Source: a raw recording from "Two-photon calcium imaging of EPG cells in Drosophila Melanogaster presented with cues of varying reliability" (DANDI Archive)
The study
The authors image EPG neurons, the head-direction (compass) cells of the Drosophila central complex, in head-fixed flies walking on an air-supported ball with a visual stripe and/or wind as direction cues. They ask how cue reliability shapes the head-direction signal, and how cues are combined and learned.

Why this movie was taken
It is one recording of many, not chosen for what it shows. A bright stripe rotates around an adult female (fly 65, 60D05/GCaMP7f) in open loop, independent of her turns; its speed, direction and position are not in the file. GCaMP7f brightens with calcium, a proxy for activity. The protocerebral bridge runs across the frame; each half maps the full circle of directions. Top: fluorescence, mean of 12 planes. Bottom: the same view, rise above each pixel's 20th percentile in the clip; leftover brain movement also shows there. Clip 0 to 29.88 s, 138 frames, about 0.22 s apart, two volumes averaged per frame; rotated, smoothed, rigidly motion-corrected in plane, fixed contrast. Averaging planes hides depth, and out-of-plane motion and bleaching are uncorrected. Scale not recorded. Heading on the ball was logged to 27 s: cumulative 109 degrees at 4 s, 238 at 10 s, 420 at 16 s, 611 at 23 s, 734 at 27 s.

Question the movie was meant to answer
Does EPG activity in the bridge change in place or strength while the stripe rotates, and does any change relate to the fly's own turning?

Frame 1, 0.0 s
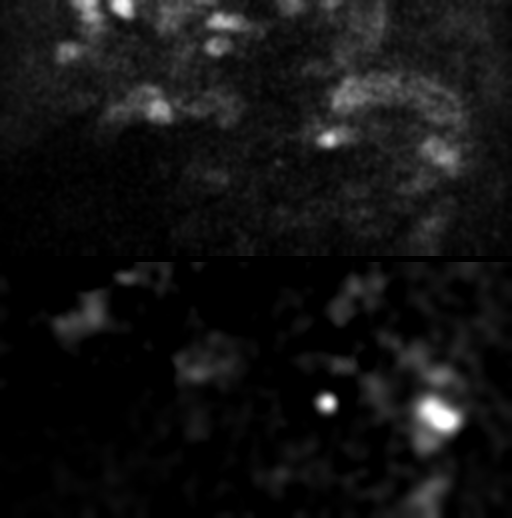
EPG neurons are the fly's compass cells: each has dendrites in a wedge of the ellipsoid body and an axon in one glomerulus of the protocerebral bridge. From other work, local excitation and broad inhibition, partly through Delta7 cells in the bridge, hold activity to one bump. PEN neurons shift that bump when the fly turns, while inhibitory ring neurons bring in visual cues and anchor it through plastic synapses. Because EPG axons alternate between the two sides, one bump appears once in each bridge half [PMC9477501]. Here the stripe rotates regardless of her turns, so visual input and self-motion can disagree, and the bump's movement may show which one it follows.

This opening frame cannot place the bump. GCaMP7f outlines two arched halves, with compact spots above them that are probably EPG cell bodies. The strong rise at the lateral end of the more strongly labelled arch, and the small round one below its medial end, look like calcium. However, the same two foci sit in the same places at the opening of another recording of this fly, so they most likely mark the first scanned volume, taken at a slightly different depth. The other half shows only a weak, diffuse rise toward the midline.

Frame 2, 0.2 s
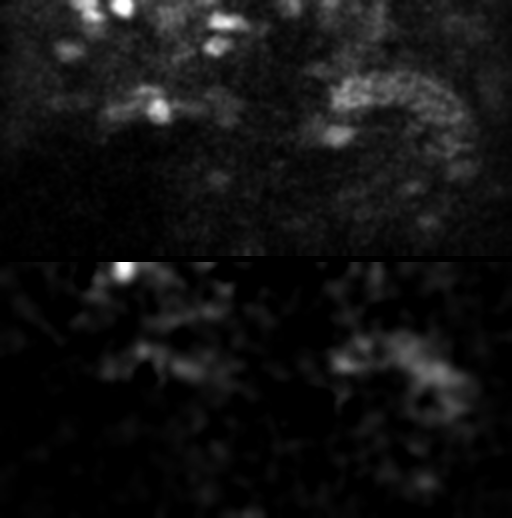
The compass network did not lose a bump in this fifth of a second; the scanned volume has most likely just settled to its working depth. Both bright foci in the more strongly labelled arch vanish together, the compact structure below the medial end changes shape and dims, and a probable cell body brightens abruptly. Since the same foci open another recording of this fly, EPG silencing is not needed to explain their loss.

What remains is the first usable view of EPG activity: a modest calcium rise spread from the middle of that arch toward its lateral side, weaker at the medial end. The other half shows a fainter rise, somewhat stronger toward the midline, which is where a second copy of a laterally placed bump should lie. Activity may therefore be centred on the lateral glomeruli, but it is still too broad and weak to call a heading, or to attribute to stripe or turning.

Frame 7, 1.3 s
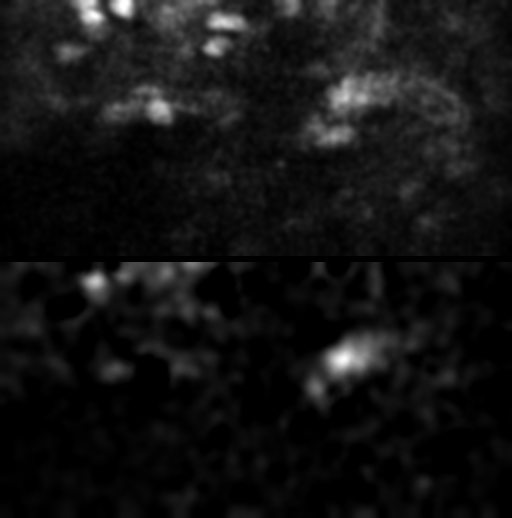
The EPG network gathers its activity into a compact bump that moves medially. In the strongly labelled half, calcium first rises along the whole arch, then drains from the lateral side over several frames while the medial glomeruli keep brightening, until one focus remains near the medial end. The arch's outline stays in place, so this gradual, ordered exchange looks like real activity. Recurrent excitation and Delta7-mediated inhibition are probably letting one direction win while the bump shifts, with slowly decaying GCaMP7f signal broadening its trailing side.

The other half changes in step: its rise is brightest medially at 0.4 s, then on its lateral side by 0.7 to 0.9 s, the parallel direction expected of paired copies. It then fades as its partner strengthens.

She turned 75 degrees within the first second, then stopped. The bump's centre moves back by roughly two glomeruli over the same interval, so PEN input driven by this turn could account for much of the shift, although the stripe could have contributed.

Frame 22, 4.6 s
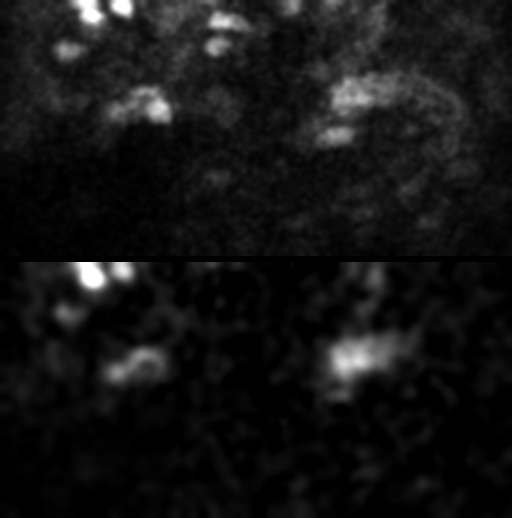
The compass network now holds its bump near the medial end of the strongly labelled half for over three seconds, as expected if recurrent excitation sustains it. The other half keeps a weaker rise on its lateral side, about where the second copy should lie.

She turned only 34 degrees between 1 and 4 s, less than one glomerulus, so a nearly stationary bump is what self-motion input would give. The rotating stripe evidently does not carry the bump around the map here, even though it keeps moving.

At the end, activity spreads laterally in the strong half and medially in the other, the parallel direction expected of paired copies. This coincides with a small turn the other way, 24 degrees back between 4 and 5 s, so PEN input may be nudging the bump in reverse. A similar spread around 2.4 s reversed without such a turn, and the structure below the strong arch changes shape now, so neither turning nor tissue movement can be settled. Some probable cell bodies brighten steadily while others do not, perhaps reflecting somatic calcium.

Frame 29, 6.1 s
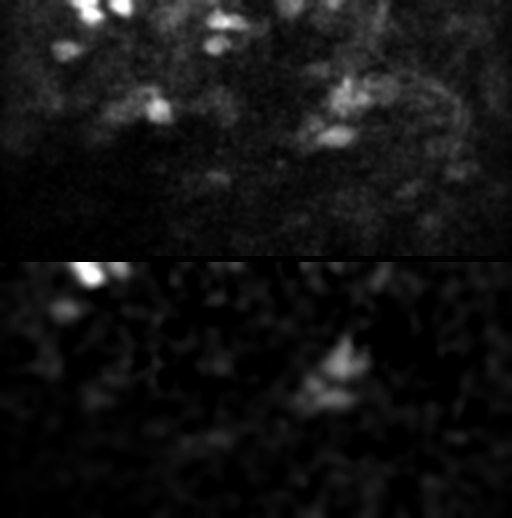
The EPG bump narrows, shifts medially and then weakens. In the strongly labelled half, calcium drains from the lateral flank after 4.8 s, leaving a compact medial focus by 5.2 s. In the other half the matching rise also loses its medial part first, shrinks to a faint lateral remnant and is nearly gone by 6.1 s. Both copies therefore retreat in the same direction around the map, reversing the spread in my last note, which was not a lasting shift. PEN input or a visual cue could drive this, as could inhibition trimming one flank.

The structure below the strong arch rises from 5.0 s as the flank empties. It may be the innermost glomerulus joining the bump, though tissue movement remains possible. The main focus loses about 40 percent of its rise in the final frame, a fall GCaMP7f could follow if EPG firing dropped.

Her turning reverses at about the same time, from 24 degrees back between 4 and 5 s to 29 degrees forward between 5 and 6 s. The medial retreat accompanies the return, so turning fits its direction, though it starts slightly before the logged reversal and covers less than one glomerulus of heading.

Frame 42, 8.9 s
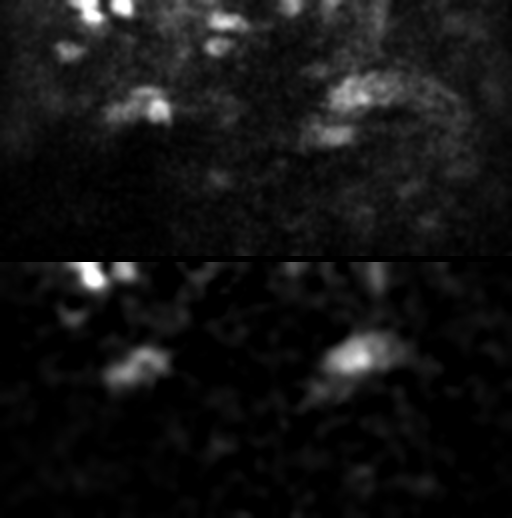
The EPG bump recovers strength and shifts laterally around the map. Until about 8.1 s calcium stays split between the medial end of the strongly labelled arch and the structure below it, while the other half is almost silent. Over the next 0.8 s the lower structure fades, the arch brightens and its activity spreads laterally. The other half lights up first toward its lateral side, then more strongly and further medially, the parallel movement expected of paired copies. This pattern supports the lower structure being the innermost glomerulus: with the bump there, its partner would sit at the far lateral end, which is barely visible here. The main focus had stayed dim for about a second after 6.1 s, so the network's drive probably did fall before recovering.

Her turning does not explain the shift. She turned 32 degrees between 7 and 8 s, when the bump stayed put, and only about 1 degree between 8 and 9 s, when it moved. The stripe's input, or slow drift of a weakly anchored bump, is the likelier cause, unless brief opposite turns cancelled within that second.

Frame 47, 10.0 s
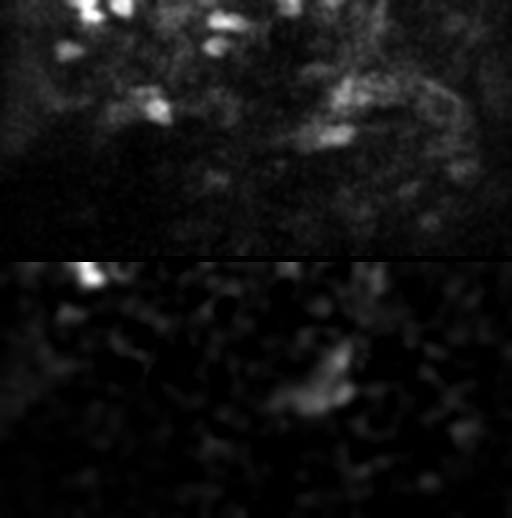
The EPG bump shifts toward the innermost glomerulus, undoing the previous move, just as she makes a fast turn. In the strong half, calcium drains from the arch, fastest between 9.4 and 9.8 s, while the structure below it rises from 9.6 s and becomes the main focus. The other half loses its medial part first and keeps a lateral remnant until 9.4 s before going quiet, so both copies again move in parallel. The handover over several frames resembles PEN or visual input pushing the bump, with GCaMP7f decay trailing behind, though the total rise also weakens. A faint rise at the lateral tip of the strong arch at 10.0 s may be the bump wrapping to a neighbouring direction, but it is too weak to trust.

She turned 84 degrees between 9 and 10 s, after hardly turning in the second before. The bump's centre moves about 80 degrees along the map in the same second, so self-motion fits this shift in both timing and size. The stripe's position would still be needed to exclude a visual cause.

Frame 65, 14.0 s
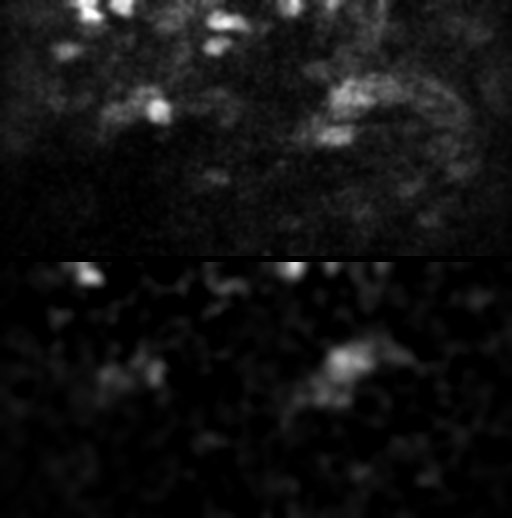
The EPG bump crosses between the innermost glomerulus and the medial arch instead of travelling around the map. From 10.3 to 10.7 s calcium sits in the lower structure and along the strong arch's lateral end, so the faint tip I distrusted at 10.0 s may have begun a wrap to neighbouring directions. The other half shows no clear matching medial rise, so the wrap is not secure. Two probable cell bodies brighten at that moment while the tissue away from the bridge looks unchanged, so they may be EPG cells tuned to those lateral directions.

The medial arch then rejoins by 11.3 s, the lower structure dominates again at 12.6 s, and the arch takes over by 14.0 s, spreading laterally. The weaker half shows lateral patches at 12.0 and 14.0 s but only one spot at 12.6 s, roughly consistent with paired copies.

She turned 108 degrees here, about two and a half glomeruli, always in one sense at each logged second. The bump instead reversed repeatedly and ended about one glomerulus away in the opposite direction from its shift during the 9 to 10 s turn. Self-motion at full gain fits poorly, so competing stripe input or weak anchoring probably pulls the bump back.

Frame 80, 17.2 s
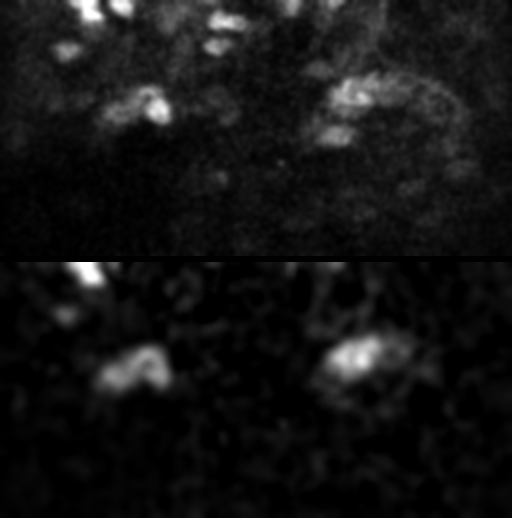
The compass network settles into a stronger EPG bump, held in two matching copies, after a brief excursion. The arch's takeover at 14.0 s did not last: by 14.4 s calcium is again mainly in the innermost glomerulus and the other half is nearly silent. The two foci share the activity at 15.0 s and weaken by 15.7 s. By 16.1 s the medial arch brightens sharply and spreads laterally, the innermost rise disappears, and the other half lights up across its lateral and more medial parts. Both copies then persist to 17.2 s, the clearest paired bump so far. The innermost glomerulus keeps its standing fluorescence while losing its rise, so wholesale tissue movement is unlikely.

The two shifts relate differently to her turning. She turned 77 degrees between 14 and 15 s, and the bump's centre moved about 75 degrees toward the innermost glomerulus by 14.6 s, as it did during her 9 to 10 s turn. Its return between 15 and 16 s came while she turned only 4 degrees, so visual input or a weakly anchored bump is the likelier cause. Recurrent excitation may then have strengthened the direction that won.

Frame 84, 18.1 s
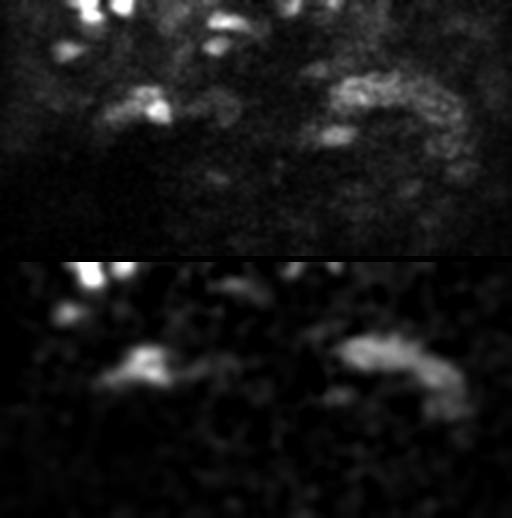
The EPG bump broadens and shifts along the map, in the same direction in both halves. In the strong half, the compact medial peak dims by 17.4 s as calcium begins extending laterally; the leading edge then advances frame by frame and by 18.1 s reaches well down the lateral side. In the other half, the lateral part fades and the rise concentrates medially, with a faint extension toward the midline. This ordered, parallel change favours real activity over tissue movement. Several probable cell bodies also brighten by 18.1 s.

PEN or visual input is probably recruiting new directions faster than the old ones lose calcium, so GCaMP7f decay may exaggerate the width. Alternatively, conflicting input may have weakened the competition that keeps the bump narrow. She turned about 33 degrees, less than one glomerulus and less than the leading edge covers. The bump also moves laterally, opposite to its shifts during her fast turns at 9 to 10 s and 14 to 15 s, although she was turning in the same sense. Self-motion is therefore an unlikely cause, and the stripe a likelier one.

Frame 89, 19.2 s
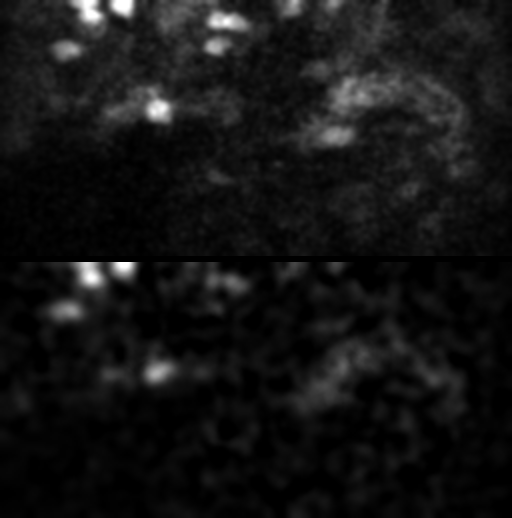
The compass network loses strength in its bump instead of carrying it onward. Both copies stay broad until about 18.8 s, then fade together over the next 0.4 s, a pace compatible with GCaMP7f shedding calcium after EPG firing falls. In the strong half the lateral part weakens first and the medial part outlasts it, until only a diffuse rise remains. That weakens my idea of a travelling bump with a decaying tail, because the older, medial directions should then have emptied first. Conflicting visual and PEN input probably recruited a wide set of cells, and inhibition or reduced drive then quieted them.

By 19.2 s a faint rise extends from the strong half's medial arch into the innermost glomerulus, perhaps the start of another shift that way. The other half keeps one compact spot where standing fluorescence is bright, so small tissue movement could contribute there.

She turned about 50 degrees here, just over one glomerulus. The retreat from the lateral side toward the innermost glomerulus runs in the direction her fast turns have accompanied, so self-motion may contribute to it, but turning alone would not explain the loss of strength.

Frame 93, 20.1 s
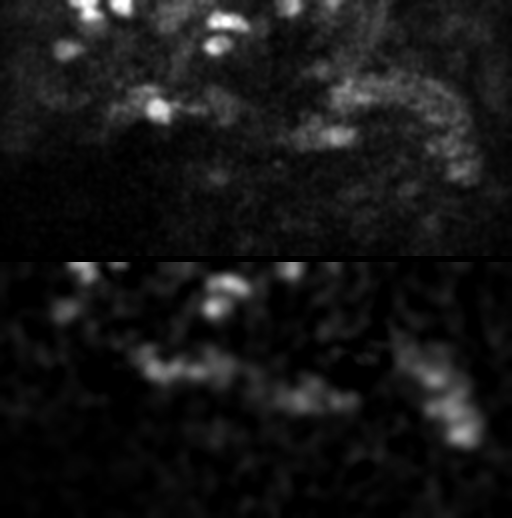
The EPG bump wraps around the end of the map while she makes one of her fastest turns, the clearest case so far. In the strong half, calcium leaves the medial arch by 19.4 s and gathers in the innermost glomerulus, so the faint rise at 19.2 s was indeed the start of a shift. At 19.8 s the lateral end lights up, and by 20.1 s the lateral side is strongest, the innermost glomerulus still raised and the medial arch empty. The other half gains a matching medial rise, faint at 19.8 s and clear at 20.1 s. This match, missing at 10.7 s, supports a true wrap between neighbouring directions.

The network probably re-forms its bump after weakening, with the innermost signal partly GCaMP7f decay. Some probable cell bodies brighten while others dim, perhaps because different EPG cells are now active.

She turned 78 degrees between 19 and 20 s, and the bump moved in the direction that accompanied her turns at 9 to 10 s and 14 to 15 s. Self-motion is therefore a good candidate. The bump's centre moves further than the turn, by roughly three glomeruli or more, so the weakened network may have jumped, or the stripe may have added to the shift.

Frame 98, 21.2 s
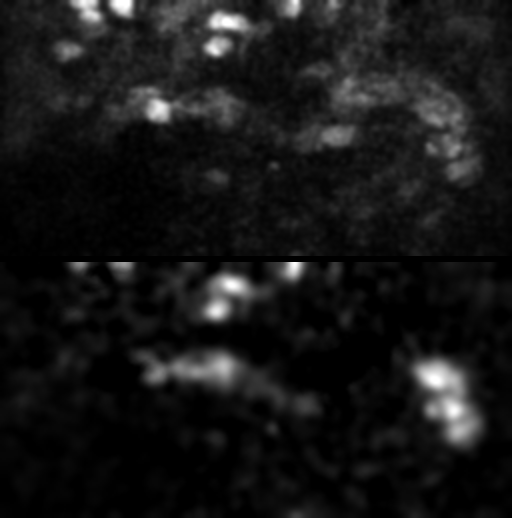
The EPG network completes the wrap and settles into a stronger bump. In the strong half, the innermost glomerulus empties gradually over about a second. That is slower than GCaMP7f decay after short bursts, about 0.1 s in mammalian boutons [PMC12045362], so these cells probably fall quiet gradually themselves. The lateral glomeruli stay active throughout, and by 21.2 s the peak has moved from the lateral tip up toward the shoulder of the arch. In the other half, calcium fades in the lateral spot while the medial part takes over, clearest from 20.9 s. Although this looks like both halves moving toward the midline, it is one direction around the map: the old end empties as the wrapped end fills.

Both copies brighten most in the final step, probably because recurrent excitation now reinforces one direction.

She turned only about 5 degrees here, having stopped at the end of her fast turn. The small further advance, about half a glomerulus for the bump's centre, is therefore more likely the network settling, or visual input, than self-motion.

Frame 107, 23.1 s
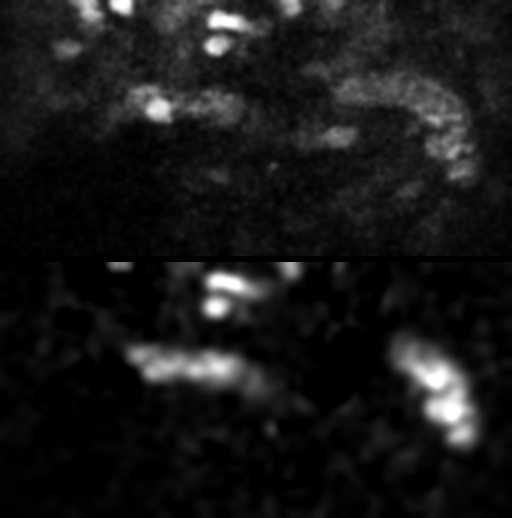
The EPG network holds its wrapped bump for nearly two seconds while she barely turns, and widens it. In the strong half, the lateral glomeruli stay active while calcium creeps over the shoulder toward the medial side, visible by 21.8 s and still present at 23.1 s. In the other half the lateral spot grows. The faint tail toward the midline dims around 22.2 s but returns from 22.9 s and is stronger at 23.1 s than at the start. The copies therefore broaden at both edges, and the peak does not clearly advance. Recurrent excitation probably sustains the bump, with stronger drive recruiting neighbouring directions on each side.

Both copies dip around 22.2 to 22.5 s and are stronger at 23.1 s, while probable cell bodies change in different ways, so wholesale depth drift is not the obvious cause.

She turned only about 7 degrees, against a drift of the bump's centre of roughly 10 degrees. A steady bump in a nearly still fly is what self-motion input would give. The stripe keeps rotating but does not carry the bump with it.

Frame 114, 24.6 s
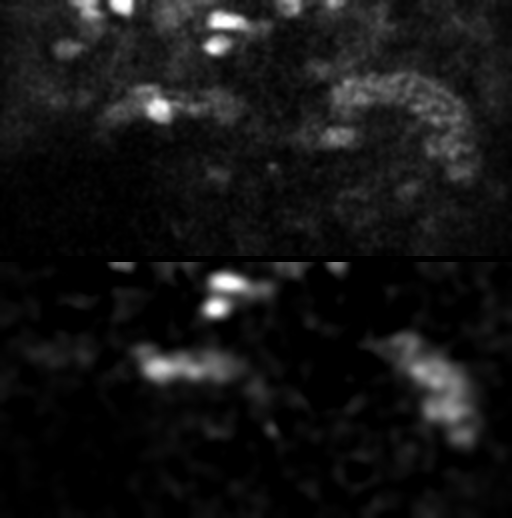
The EPG bump stays almost in place but loses strength. In the strong half, the lateral glomeruli are brightest around 23.3 s, then dim over more than a second, with the lateral tip fading early. From 24.4 s a faint rise extends further over the shoulder toward the medial arch. In the other half, the tail toward the midline shrinks after 23.6 s and the medial part dims more than the lateral spot, so both copies shift slightly in parallel. The lateral spot has bright standing fluorescence, so its lead is less certain.

PEN or visual input is probably recruiting the next direction weakly while the old cells' drive falls. Weakening before a shift also preceded the wrap at 19.2 s, so recurrent support may be slipping again. The main probable cell bodies stay bright, which argues against wholesale depth drift.

She did not turn measurably here: the log stays at 611 degrees. The bump's centre moves only about 10 degrees, a quarter of a glomerulus, so its stability matches her heading. Without turning, the slight shift and the loss of strength need another cause, such as visual input or the reduced drive itself.

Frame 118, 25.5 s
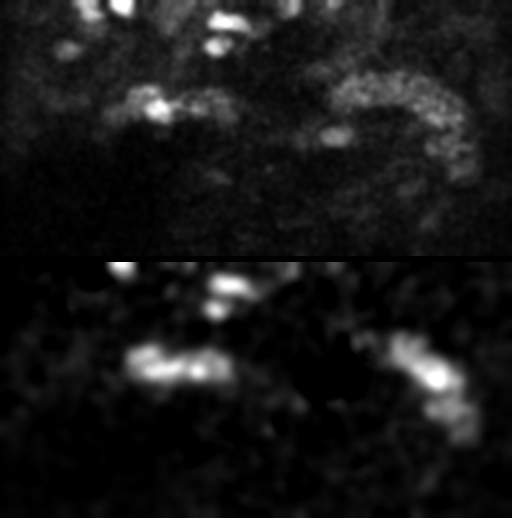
The EPG bump regains strength and moves onward around the map, so the weakening in my last note did not lead to a collapse like the one at 19.2 s. In the strong half, calcium is still spread along the lateral glomeruli at 24.9 s. The lateral tip then dims while the shoulder brightens, and by 25.3 to 25.5 s the peak sits there with a leading edge toward the medial arch. The other half fills its lateral edge and its medial margin retreats slightly, the parallel direction expected of paired copies, although its middle also brightens, so that copy broadens more than it shifts.

PEN or visual input has probably carried activity to the next direction, where recurrent excitation now reinforces it. The two main probable cell bodies do not brighten along with the bump, so a depth change is a less likely cause.

She begins to turn again after more than four seconds of near stillness: the log is flat to 25 s and then gains 60 degrees by 26 s, perhaps 30 of them within this interval. The bump starts to shift at about 25.1 s, in the direction her earlier fast turns accompanied. Self-motion therefore fits the timing and direction, though the bump's centre moves only about 15 to 20 degrees.

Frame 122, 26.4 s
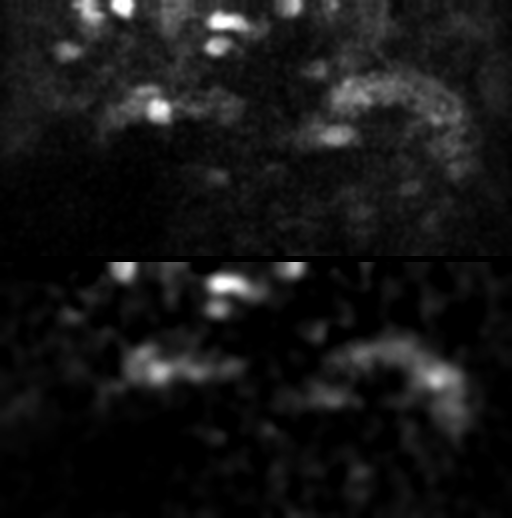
The compass network's recovered bump lasts only about half a second before it weakens and loses its shape. Both copies hold until 26.0 s, then dim together over the next two frames, a pace that GCaMP7f decay after reduced EPG firing could produce. In the strong half, the peak stays at the shoulder while a weak rise spreads over the medial arch and, by 26.4 s, into the innermost glomerulus. The other half dims more in its medial part than around its lateral spot, the parallel direction expected, though that spot's standing fluorescence is bright.

PEN or visual input may be recruiting onward directions as inhibition loosens its hold on the bump. However, the innermost rise appears in one frame, alongside a new spot above the arch and a brightening probable cell body, so depth drift may contribute.

She turned about 50 degrees here, just over one glomerulus, in the middle of a fast turn. The peak barely moves and the bump's centre shifts less than half a glomerulus, so the bump lags behind her turning at full gain. The faint onward spread lies in the expected direction, so the shift may be under way but incomplete.

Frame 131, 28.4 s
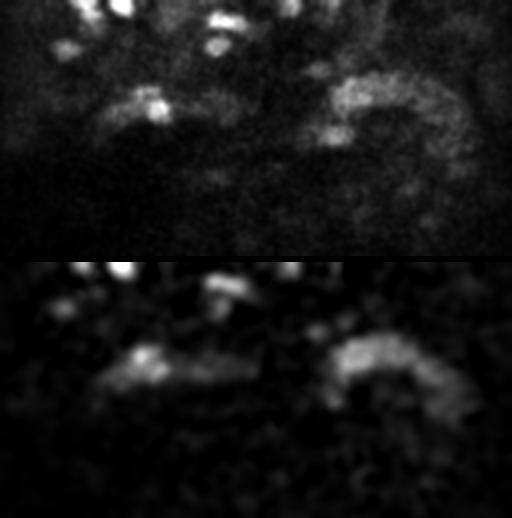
The EPG bump hands over from the lateral shoulder to the medial arch, moving onward around the map in both halves. In the strong half, calcium builds over the medial arch by 27.5 s while the shoulder is still raised. The lateral side then drains from 27.7 s, leaving the peak near the medial end by 28.4 s. In the other half, the tail toward the midline fades as calcium grows around and beyond the lateral spot. PEN or visual input probably recruited the new directions before inhibition quieted the old ones, with GCaMP7f decay lengthening the overlap. The innermost rise at 26.4 s weakened by 27.5 s, so it was not the bump's next position.

Her log ends at 27 s, before most of this move. She turned 122 degrees between 25 and 27 s, and the bump's centre has moved by about 110 degrees between 25 and 28.4 s, in the direction that accompanied her earlier fast turns. The sizes agree, but most of the bump's move comes after the last logged heading. It may be a delayed response to that turn, further unlogged turning, or visual input, and these cannot be separated here.

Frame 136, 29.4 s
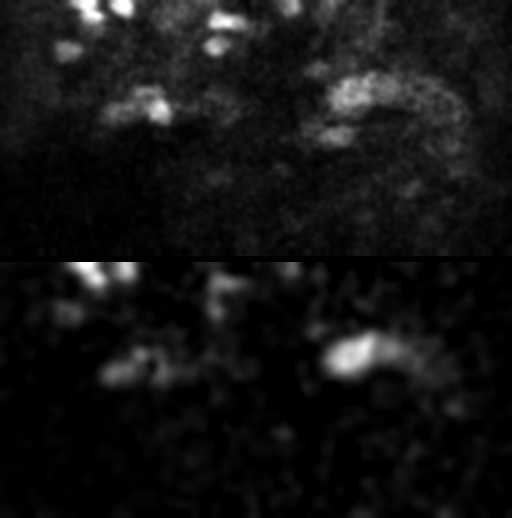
The EPG bump sharpens at the medial arch, completing the handover rather than moving on. In the strong half, the lateral flank loses most of its rise by 28.6 s. Some of it returns weakly around 29.0 s, then fades again, leaving a compact, brighter focus near the medial end by 29.4 s. The other half loses its tail toward the midline after 29.0 s, and what remains sits further laterally, so the trailing side empties in parallel in both copies. Recurrent excitation and Delta7-mediated inhibition are probably concentrating activity in one direction while old GCaMP7f signal decays.

The innermost glomerulus keeps only its standing fluorescence, so the bump has not reached it. The weaker copy dims in the last frame as its partner brightens, with a gap opening beside its brightest standing spot; tissue movement probably contributes there.

Her heading is no longer logged, so this narrowing cannot be tied to turning, and the stripe's contribution remains unknown.

